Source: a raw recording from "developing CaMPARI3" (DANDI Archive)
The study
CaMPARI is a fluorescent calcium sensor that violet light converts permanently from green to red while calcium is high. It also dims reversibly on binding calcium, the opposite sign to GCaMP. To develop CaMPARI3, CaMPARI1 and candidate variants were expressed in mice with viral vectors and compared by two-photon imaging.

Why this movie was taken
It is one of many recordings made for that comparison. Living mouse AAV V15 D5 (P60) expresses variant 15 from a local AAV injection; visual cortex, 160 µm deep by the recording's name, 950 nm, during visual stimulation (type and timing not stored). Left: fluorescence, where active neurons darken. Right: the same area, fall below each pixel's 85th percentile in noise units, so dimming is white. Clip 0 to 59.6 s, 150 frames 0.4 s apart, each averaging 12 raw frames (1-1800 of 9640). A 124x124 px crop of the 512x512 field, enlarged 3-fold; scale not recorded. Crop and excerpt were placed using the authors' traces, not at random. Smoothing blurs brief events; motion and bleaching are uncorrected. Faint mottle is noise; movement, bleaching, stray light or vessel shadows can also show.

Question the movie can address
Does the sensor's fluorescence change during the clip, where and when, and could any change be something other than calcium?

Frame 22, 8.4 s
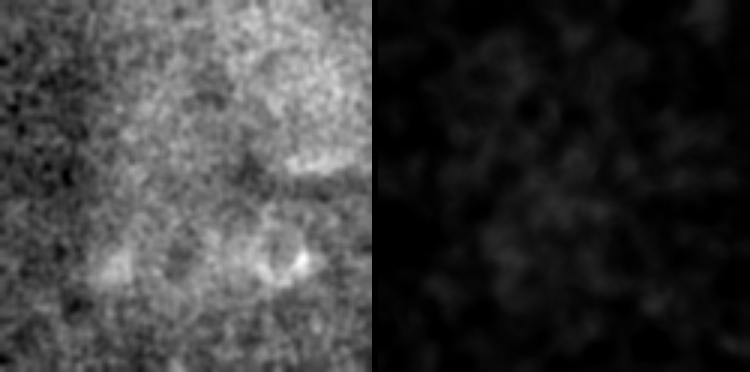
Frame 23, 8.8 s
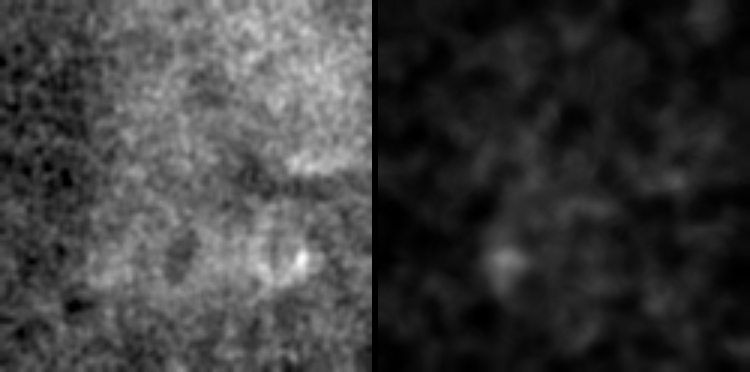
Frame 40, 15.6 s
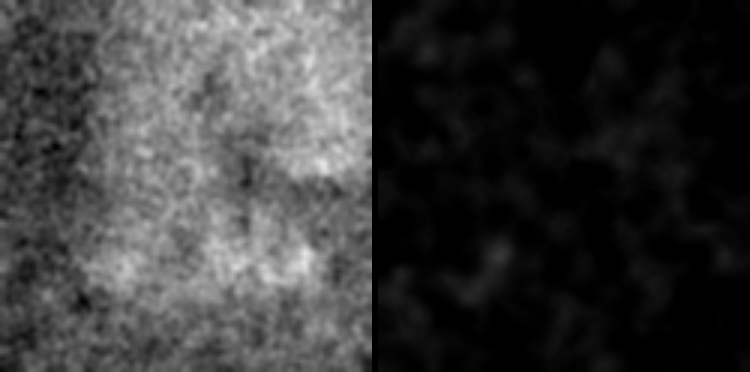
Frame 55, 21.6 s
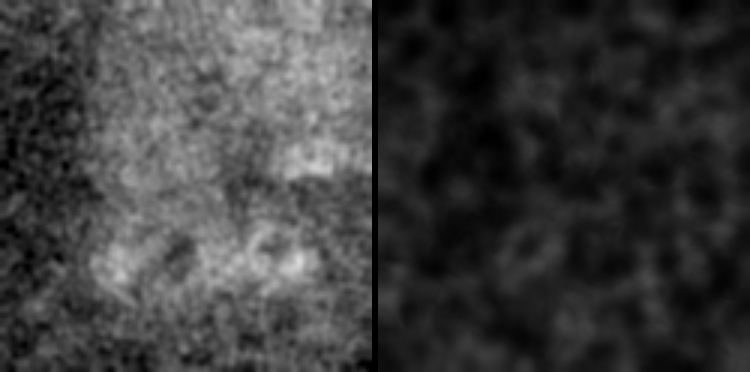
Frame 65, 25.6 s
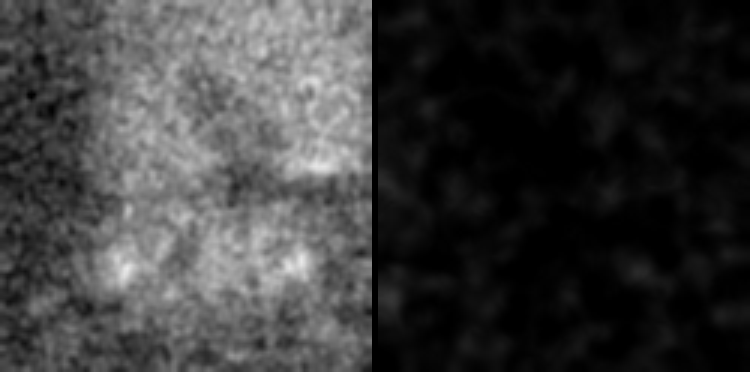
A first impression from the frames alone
One compact body dims strongly in cycles 1, 4 and 5 of the 12 s rhythm but hardly in cycles 2 and 3. Seen: strong local falls at the same place start near 8.4, 44.4 and 56.4 s, each close to a shared dimming. During the shared dimmings near 20.4 and 32.4 s the body fades only a few per cent more than its surroundings. The first two strong falls reverse over seconds. Known: CaMPARI dims reversibly when it binds calcium. Inference: a soma or thick process may be firing selectively, because of stimulus tuning, trial-to-trial variability or a change in brain state. A common light change should not single out one body in only some cycles. A change in depth remains possible.

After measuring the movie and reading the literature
One visual cortex body dims strongly, then weakly
Every 12 seconds, most likely when a picture was shown to the mouse, the imaged field dims slightly, and one bright cell-sized body dims far more on three of five occasions, as expected of a visual cell that responds unequally from one presentation to the next.

Not tested, because the data are missing: the stimulus log, repeats of each direction, axial motion and the authors' trace. So the cause of the uneven responses is open.

What is seen. One compact body in mouse visual cortex loses 75-88% of its local contrast in 3 of 5 successive 12 s cycles (1, 4 and 5) and much less in the other 2. The strong changes are about -227, -162 and -127 units; 127 control positions never exceed 44 either way with a flat baseline. The weak cycles are less certain: cycle 3 is about -50, and cycle 2 runs from -9 to -69 depending on the baseline. They are weak, not absent. The first two strong falls reverse over seconds, incompletely.

Why it probably happens. Onsets sit 8-9 s into each 12 s cycle. The field as a whole dims on the same rhythm in 5 of 5 other movies, clearly in 4. Measured on each recording's own clock, the field minimum falls at 10.80 s here, 10.82 s in the same mouse's other recording and 11.1-12.3 s in CaMPARI1 mice. Separate animals share no clock, so the rhythm most likely comes from the experiment: 8 s blank, then 4 s stimulus. A related CaMPARI study used 4 s gratings with 4 or 8 s of gray. However, this file is too short for that study's 40 trials at 12 s, so its protocol must differ.

CaMPARI dims as calcium rises (established). The simplest reading is a visual cell responding unequally between presentations, over a shared neuropil response, which in mouse visual cortex is more reliable than single cells. Spots with uneven responses also appear in 4 of 5 other movies, though they were picked for dimming.

Motion. Sideways shift accounts for 68% of the variance of the local trace, which speaks against the reading. But a static image moved along the measured path keeps the body's contrast at 220-276, while the real contrast falls to 10. Depth motion remains. The dark oval and some dark spots also lose contrast, and the ring cell loses up to 20% against the whole field in cycle 1, though it holds steady against its own surroundings. I leave depth motion at about 8%.

Excerpt. The crop was chosen for its clearest dip, so frequency cannot be inferred. A third of the body's pixels clip before cycle 1, which understates that fall.

Novelty. PMC9871923 already reports direction-dependent dimming of CaMPARI1 and 2 in visual cortex neurons. Only the variant is new; no CaMPARI3 paper was found.

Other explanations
1) Sideways motion (under 1% as the cause of the strong falls). For: shift explains 68% of the variance. Against: moving a static image of the field along the measured path changes the body's contrast only between 220 and 276, while the real trace spans 10-267; even 3 px shifts leave 184 or more. Cycle 2 has a 1.2 px excursion without a strong fall.

2) Depth motion (about 8%). No axial data exist, so the decisive test cannot be run. For: shifts of 1-2 px accompany most cycles; some dark spots lose contrast in every cycle (e.g. -113->-73, -80->-47, -80->-44), the oval loses contrast in cycles 1, 4 and 5 but not 2 (-122->-103, -122->-123, -119->-82, -127->-108), and field gain falls to 0.84-0.92 in strong dips. Against: the nearby ring cell changes little against its own surroundings (105->99, 82->95, 90->86); in cycle 1 contrast is already 256->51 when x shift is 0.2 px, and at 14-15.6 s it is still 79-136 with the shift reversed. Caution: measured against the whole field, the ring does lose up to about 20% in cycle 1 (150->118).

3) Common light, gain or hemodynamic change (about 2% for the local fall). It cannot remove 75-88% of one body's contrast alone. It remains possible for part of the shared dimming.

4) Bleaching or photoconversion (under 2%): may explain incomplete recovery, not reversible locked falls.

5) Spontaneous activity (about 3%): unlikely to keep to one phase.

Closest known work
Nearest: PMC9871923 (opened). CaMPARI1 and 2 dim in mouse V1 neurons during 4 s drifting gratings, and some cells respond differently between directions. Same area, wavelength, frame rate and signal sign; differs in sensor variant, known stimulus and population statistics. What is left as new here: only that variant 15 shows it.

PMC6202339 (opened): CaMPARI2 fluorescence changes in mouse V1 to gratings in eight directions, with selective cells.

PMC5519560 (opened): mouse V1 neuropil responds more reliably than neighbouring cells, more so under light anaesthesia. This fits a shared dimming on all five cycles beside an uneven body. OGB/GCaMP6s, not CaMPARI.

PMC10570384 (search only; not opened): CaMPARI snapshots in freely moving mice.

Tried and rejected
Two registrations, body masked; falls survive. Simulated lateral motion cannot reproduce them. Bright-limit clipping is present before cycle 1 but shrinks rather than creates the fall. Three baseline choices: the cycle 2 response varies from -9 to -69, the strong cycles hold. Periods of 6 and 8 s fit the control movies worse than 12 s. Failed or uninformative: a software argument error (rerun in 6) and autocorrelation over five cycles. Direction order not recoverable from text.

Excerpting and averaging: crop and excerpt were chosen for the clearest dip, so a strong fall somewhere is expected and says nothing about how common such cells are. Averaging 12 frames and 0.4 s smoothing blur onsets by about a second at most; they cannot make falls lasting seconds or the differences between cycles.

